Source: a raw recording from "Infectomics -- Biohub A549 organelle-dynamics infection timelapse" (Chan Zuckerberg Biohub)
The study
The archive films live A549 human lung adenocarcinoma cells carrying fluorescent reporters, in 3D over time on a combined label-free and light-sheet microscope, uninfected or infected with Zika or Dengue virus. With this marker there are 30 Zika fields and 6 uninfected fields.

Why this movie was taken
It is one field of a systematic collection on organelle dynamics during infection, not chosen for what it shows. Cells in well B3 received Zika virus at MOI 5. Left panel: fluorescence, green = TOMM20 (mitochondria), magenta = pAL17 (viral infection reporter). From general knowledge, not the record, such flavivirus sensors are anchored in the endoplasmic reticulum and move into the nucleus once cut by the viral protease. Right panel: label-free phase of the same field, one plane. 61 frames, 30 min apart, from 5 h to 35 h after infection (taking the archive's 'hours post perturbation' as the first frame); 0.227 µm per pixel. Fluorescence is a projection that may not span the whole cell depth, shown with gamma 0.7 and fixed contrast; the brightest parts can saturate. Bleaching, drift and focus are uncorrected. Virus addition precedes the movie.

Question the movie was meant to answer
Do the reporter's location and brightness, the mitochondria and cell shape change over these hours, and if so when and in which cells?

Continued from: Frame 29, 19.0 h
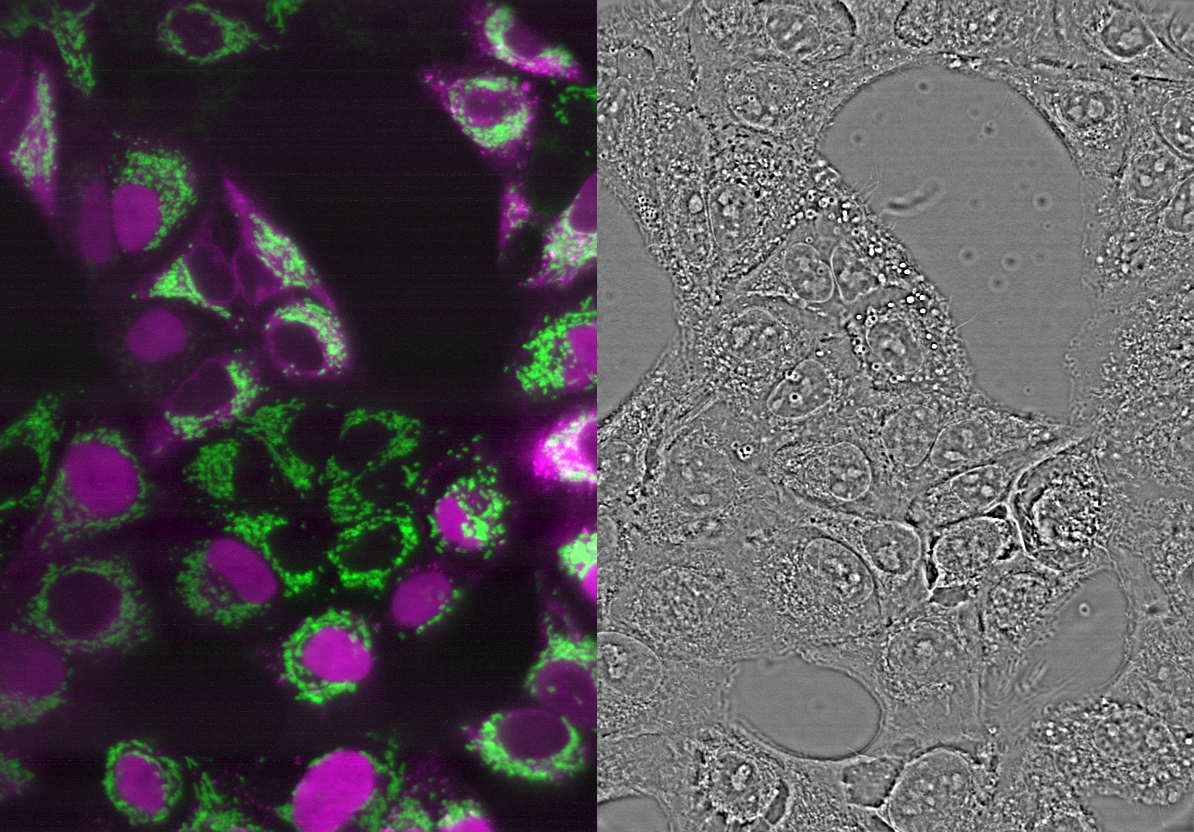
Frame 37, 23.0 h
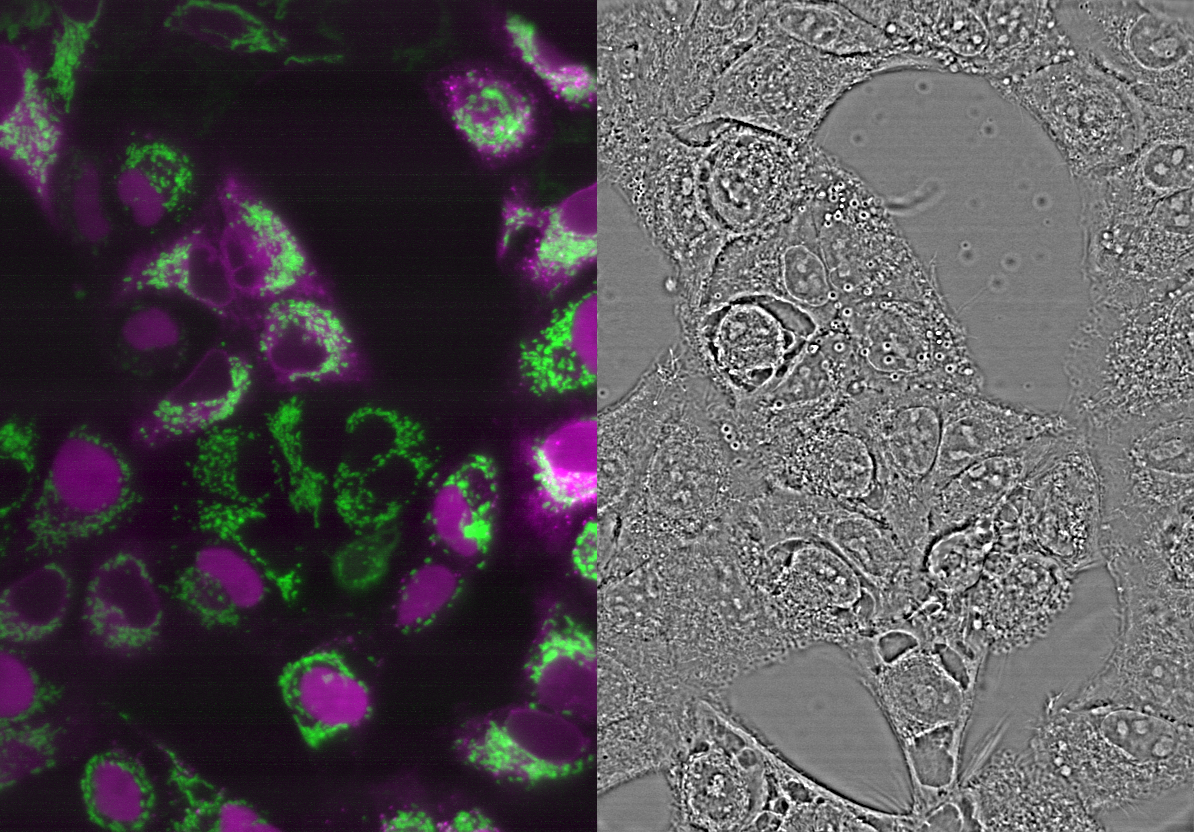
The first probable cell death appears in the retracting TOMM20-only cell. Its fragmented mitochondria still ring the nucleus at 22.0 h, but by 22.5 h TOMM20 becomes dim and diffuse, and by 23.0 h the cell is a small, refractile body. Mitochondrial collapse probably accompanies this, by apoptosis or another route; without reporter, infection remains unreadable.

Its neighbour, the mitochondria-rich daughter, gathers mitochondria into a bright clump but survives and elongates with nuclear pAL17 retained. The elongated cell above the first candidate becomes a narrow bridge between widening gaps, still reporter-rich in its nucleus. The candidate contracts toward the lower edge and can no longer be followed confidently.

Retraction also appears in two nuclear-reporter cells beside the vesicle-rich daughters. Both keep bounded nuclei for over two hours, too long for the divisions seen here. Both gained nuclear pAL17 between 11 and 16 h, and it only fades slowly now, so retraction follows their reporter shift by several hours, as expected if infection is straining them.

A cell at the right edge is later in this course: its cytoplasmic pAL17 is the brightest in the field, and its dim nucleus begins to brighten at 22.5 h. Elsewhere, a dim-nucleus cell rounds at 19.5 h and yields two dim-nucleus daughters by 20.0 h, so proliferation continues alongside injury.

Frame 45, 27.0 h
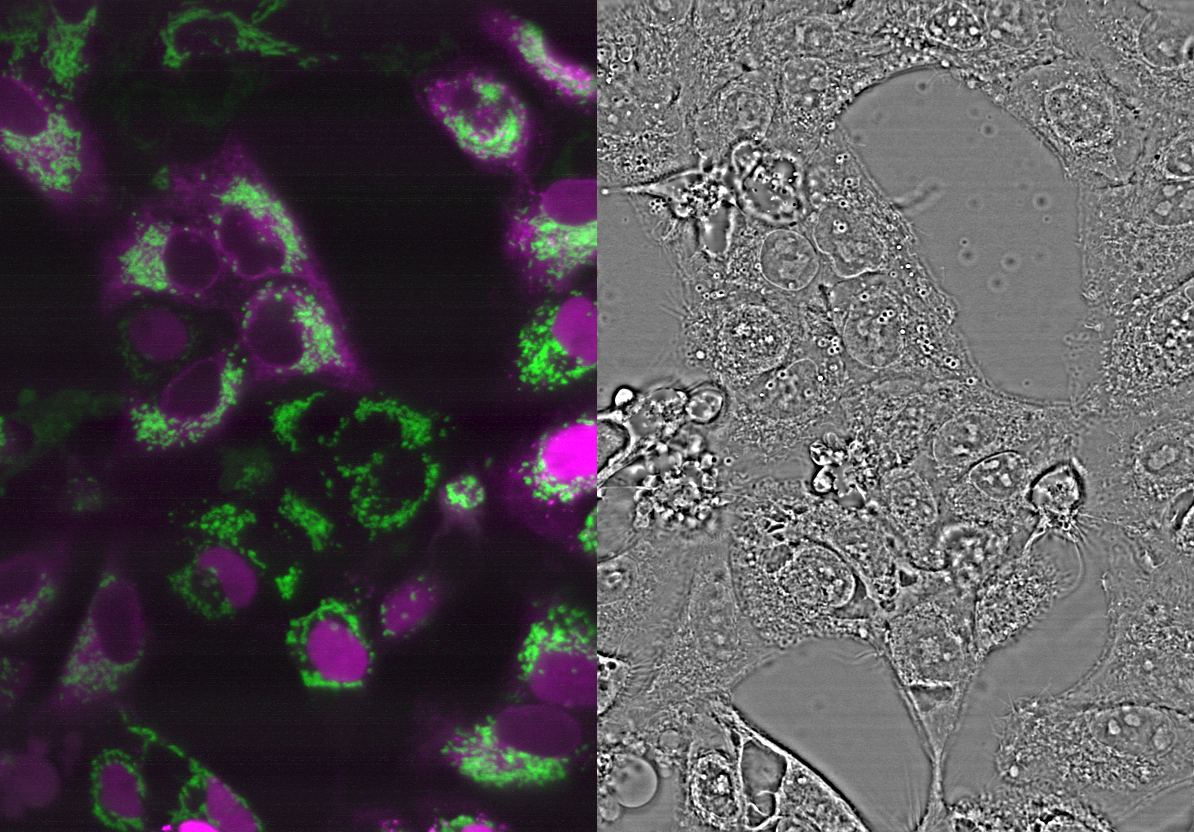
The clearest sign of sensor cleavage so far comes from the bright cell at the right edge. Its nucleus rises from half as bright as its cytoplasm at 23 h to twice as bright at 27 h, reaching the recording limit by 26.5 h, while its cytoplasmic pAL17 falls by about 40%. This opposite change fits transfer from ER to nucleus better than rising expression. The cell stays spread.

Cell death now spreads, often abruptly. The two nuclear-reporter cells side by side above the vesicle-rich daughters bleb and lose nuclear pAL17 at 24.0 and 24.5 h, and a TOMM20-only cell at the left edge collapses alongside. The large nuclear-reporter cell left of the TOMM20-only cluster keeps a bounded signal to 26.5 h, then is a blebbed, reporter-free mass by 27.0 h; membrane rupture probably lets soluble reporter escape. The leftmost cell of the cluster also collapses. The mitochondria-rich daughter, which I called a survivor, shrinks to a refractile body by 26.0 h, a slower, more apoptosis-like course; its mitochondria-poor sister survives.

Proliferation persists: a dim-TOMM20 cell divides at the upper colony edge at 23.5 h, and a TOMM20-only cell within the cluster rounds at 26.0 h and splits by 26.5 h. The lower retracting cell re-spreads by 25.0 h. Every followed cell with readable reporter that died had a reporter-rich nucleus, while the vesicle-rich daughters stay spread, so nuclear pAL17 now tracks death, though some such cells survive.

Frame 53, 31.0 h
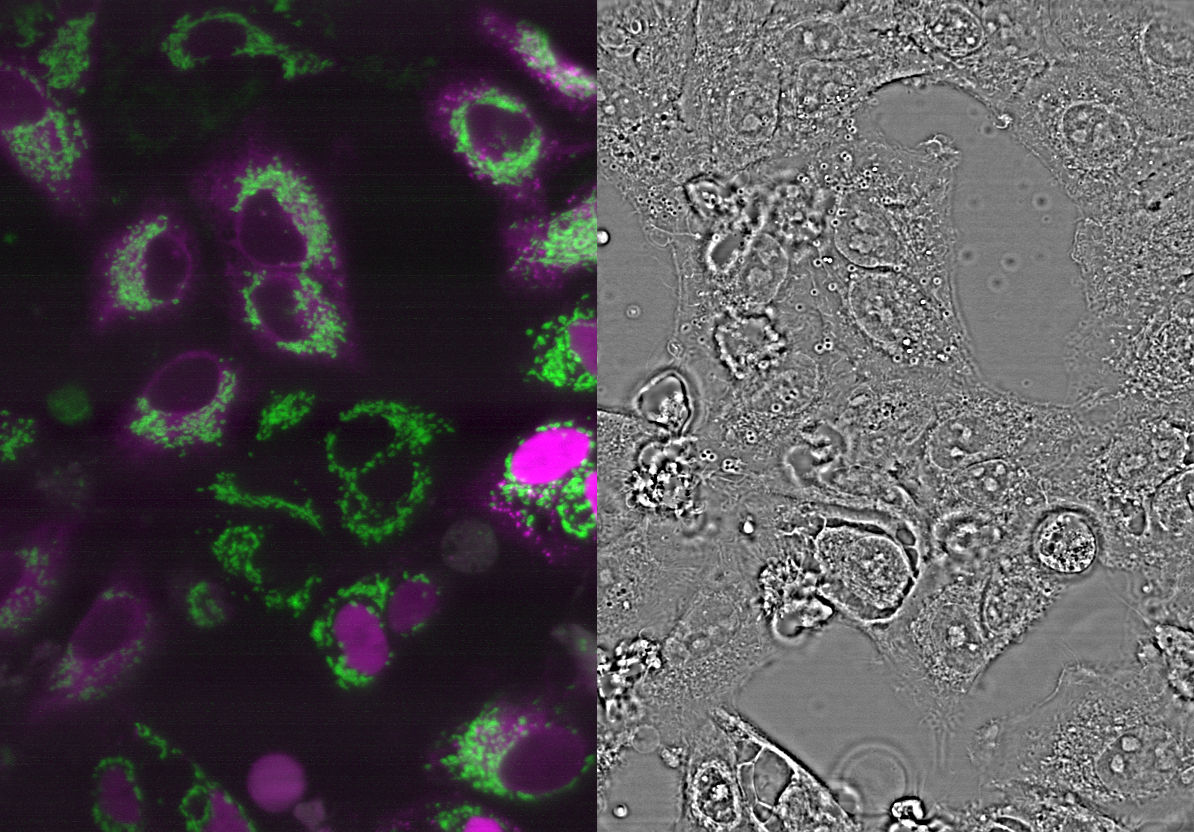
Cells keep dying one at a time, and probable membrane rupture removes nuclear pAL17 from several more. The weakly reporting cell among the vesicle-rich daughters keeps a bounded nuclear signal through 29.5 h, then is a blebbed, reporter-free mass by 30.5 h. It is the cell that re-spread at 25.0 h, so that recovery was only temporary. The nuclear-reporter cell below the TOMM20-only cluster collapses by 30.0 h, leaving a small mitochondrial remnant.

The most informative death is in the sister pair born at 16.5 h. The upper sister's nucleus, dimmer than its cytoplasm until about 26 h, matches it by 27 h and is nearly twice as bright at 29.0 h as the cell contracts; it condenses at 29.5 h and fades. The contraction itself exaggerates the last step. The lower sister keeps a reporter-poor nucleus and stays spread. A nuclear shift thus preceded death in one sister and was absent in the survivor.

The shrunken mitochondria-rich daughter loses distinct TOMM20 by 28.5 h and swells into a pale sphere, suggesting secondary necrosis after an apoptosis-like death.

The narrow bridge breaks by 28.5 h, and its reporter-rich cell probably recoils into the colony alive. The strongly nuclear-reporter cell at the right edge keeps its mitochondria. The vesicle-rich daughters retain reporter-poor nuclei, one extending into open space, as expected of cells without substantial sensor cleavage.

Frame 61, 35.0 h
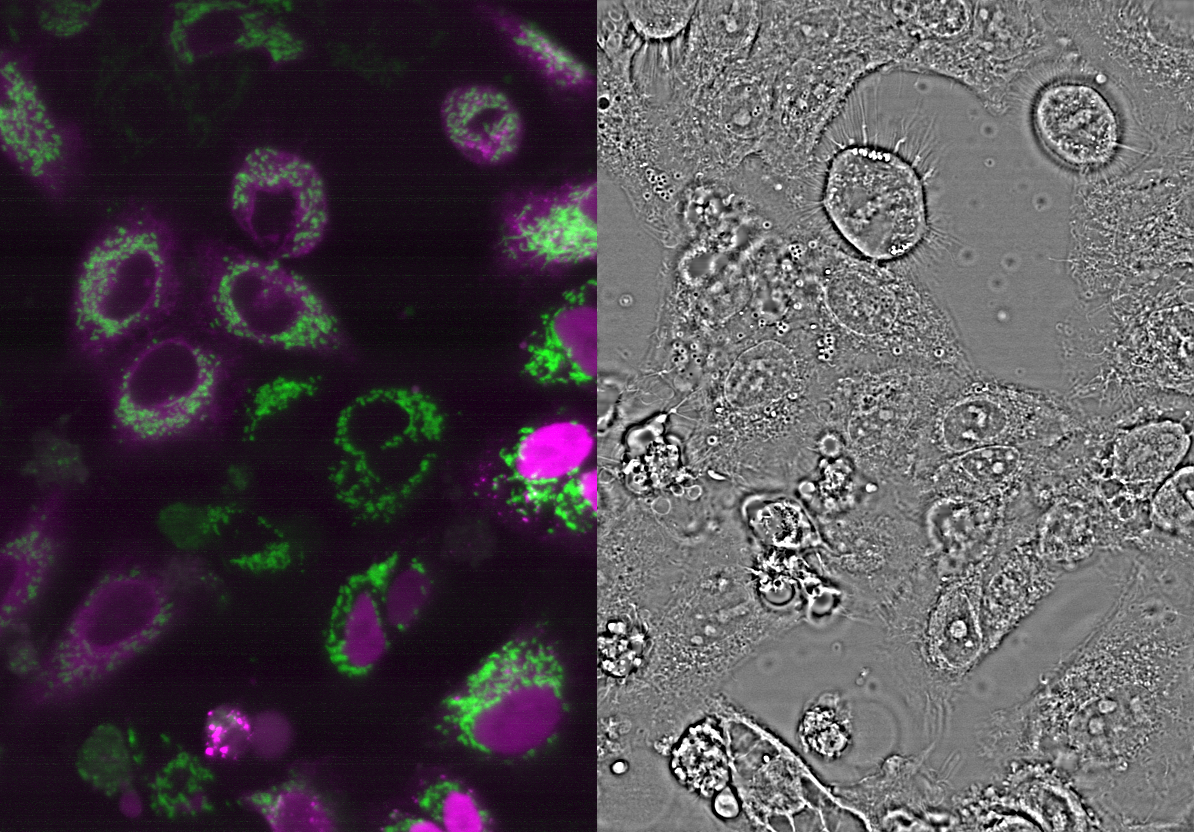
Three cells round up together at the end, two of them with visibly reporter-poor nuclei, so this infected field still divides while neighbours die. The upper of the paired vesicle-rich daughters and the ring-shaped cell across the open space stay flat through 34.5 h, then are thickened bodies with radiating retraction fibres at 35.0 h. Their mitochondria surround an irregular core, and both show a faint phase bar, possibly chromosomes. This probably is mitosis, roughly a cell cycle after the daughters' birth, but no split is seen.

A new cell meanwhile shows the reporter shift: the surviving lower sister of the 16.5 h division, reporter-poor until 32 h, nearly doubles its nuclear pAL17 by 35 h while staying spread, so sensor cleavage probably begins late in some cells.

Death continues. The sharply bordered TOMM20-only cell collapses between 32.5 and 33.0 h, and its elongated TOMM20-only neighbour blebs from 33.5 h and releases diffuse TOMM20 by 34.0 h. Near the lower left, the formerly tapered cell loses nuclear pAL17 by 32.0 h, then holds only diffuse TOMM20 by 34.5 h, consistent with rupture.

The strongly nuclear-reporter cell at the right edge keeps its mitochondria but draws in sharp borders. All four vesicle-rich daughters remain alive and reporter-poor. Nuclear pAL17 therefore marks the cells at risk, although not all have died and TOMM20-only deaths stay unreadable.

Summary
Zika translates its polyprotein at the ER and cuts it with NS2B-3; if pAL17 works as assumed, that cut frees reporter into the nucleus. At 5 h this A549 colony is flat, motile and mosaic: some cells carry both markers, others little but TOMM20. Nuclei hold a smooth baseline of pAL17, as in uninfected fields. From 7 h one elongated cell's nucleus brightens, roughly doubling by 12 to 14 h. From about 11 h several others follow, and by 17 h many nuclei outshine their cytoplasm; a right-edge cell (22.5 to 27 h) and two sisters (before 29 h and from 33 h) shift later. Mitochondria move between threads, rings and caps, and become fragmented and crowded around division. Divisions finish at about 5.5, 7.5, 15, 16.5, 20, 23.5 and 26.5 h. From 17 h some cells retract. One TOMM20-only cell collapses by 23 h, then reporter-positive and TOMM20-only cells die individually, often by apparent rupture that empties nuclear pAL17. At 35 h cells with reporter-poor nuclei survive, and three cells round up, probably for mitosis.

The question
The movie answers it largely. Nuclear pAL17 rises in one cell from 7 h and in many at 11 to 17 h, against a field that dims; two uninfected fields show no comparable wave, with at most two such nuclei each through 19 h. The delay resembles the roughly 8 h onset of a similar sensor in dengue infection [PMC9640912]. The vesicle-rich lineage stays reporter-poor to 35 h. Mitochondria change reversibly throughout; lasting shortening accompanies retraction from 17 h, and diffuse TOMM20 marks collapse from 22.5 h. Shape changes are mostly migration and division until about 16.5 h, then include retraction and death. Dead, blebbed material accumulates from about 20 h, but not in the two uninfected fields. Frames at 5, 11, 17, 27 and 35 h show this sequence. Early nuclear signal, projection, bleaching and unreadable TOMM20-only cells still prevent dating infection or attributing each death to Zika.

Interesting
1. The nuclear shift comes before death. Of ten followed cells whose nuclei outshone their cytoplasm at 20 h, seven died by 35 h. Of ten with dimmer nuclei, including the four vesicle-rich daughters, one died, and only after its nucleus had brightened. The pattern is clear in this field; whether the survivors escaped or restrict the virus is not. Staining for NS3 or double-stranded RNA at the end would test this.

2. Cells appear to die by two routes: abrupt blebbing with reporter loss within about an hour (24 to 24.5, 27 and 30 h), and slow shrinkage followed by swelling (26 to 31 h). I am moderately sure of the difference, not the mechanisms: A549 cells lacking RIG-I die of Zika by apoptosis with both shrinkage and blebbing [PMC7349056]. Caspase and membrane-permeability dyes, with inhibitors of each pathway, would separate them.

3. Sisters diverge. At 15 h one daughter receives nearly all visible mitochondria and later dies, while its mitochondria-poor sister survives. Of the pair born at 16.5 h, one shifts its reporter and dies at 29.5 h; the other shifts only from 33 h. Unequal inheritance of organelles or viral material might set the timing, but two pairs could be chance. Sister-pair tracking through full-depth volumes, in infected and uninfected fields, would test it.

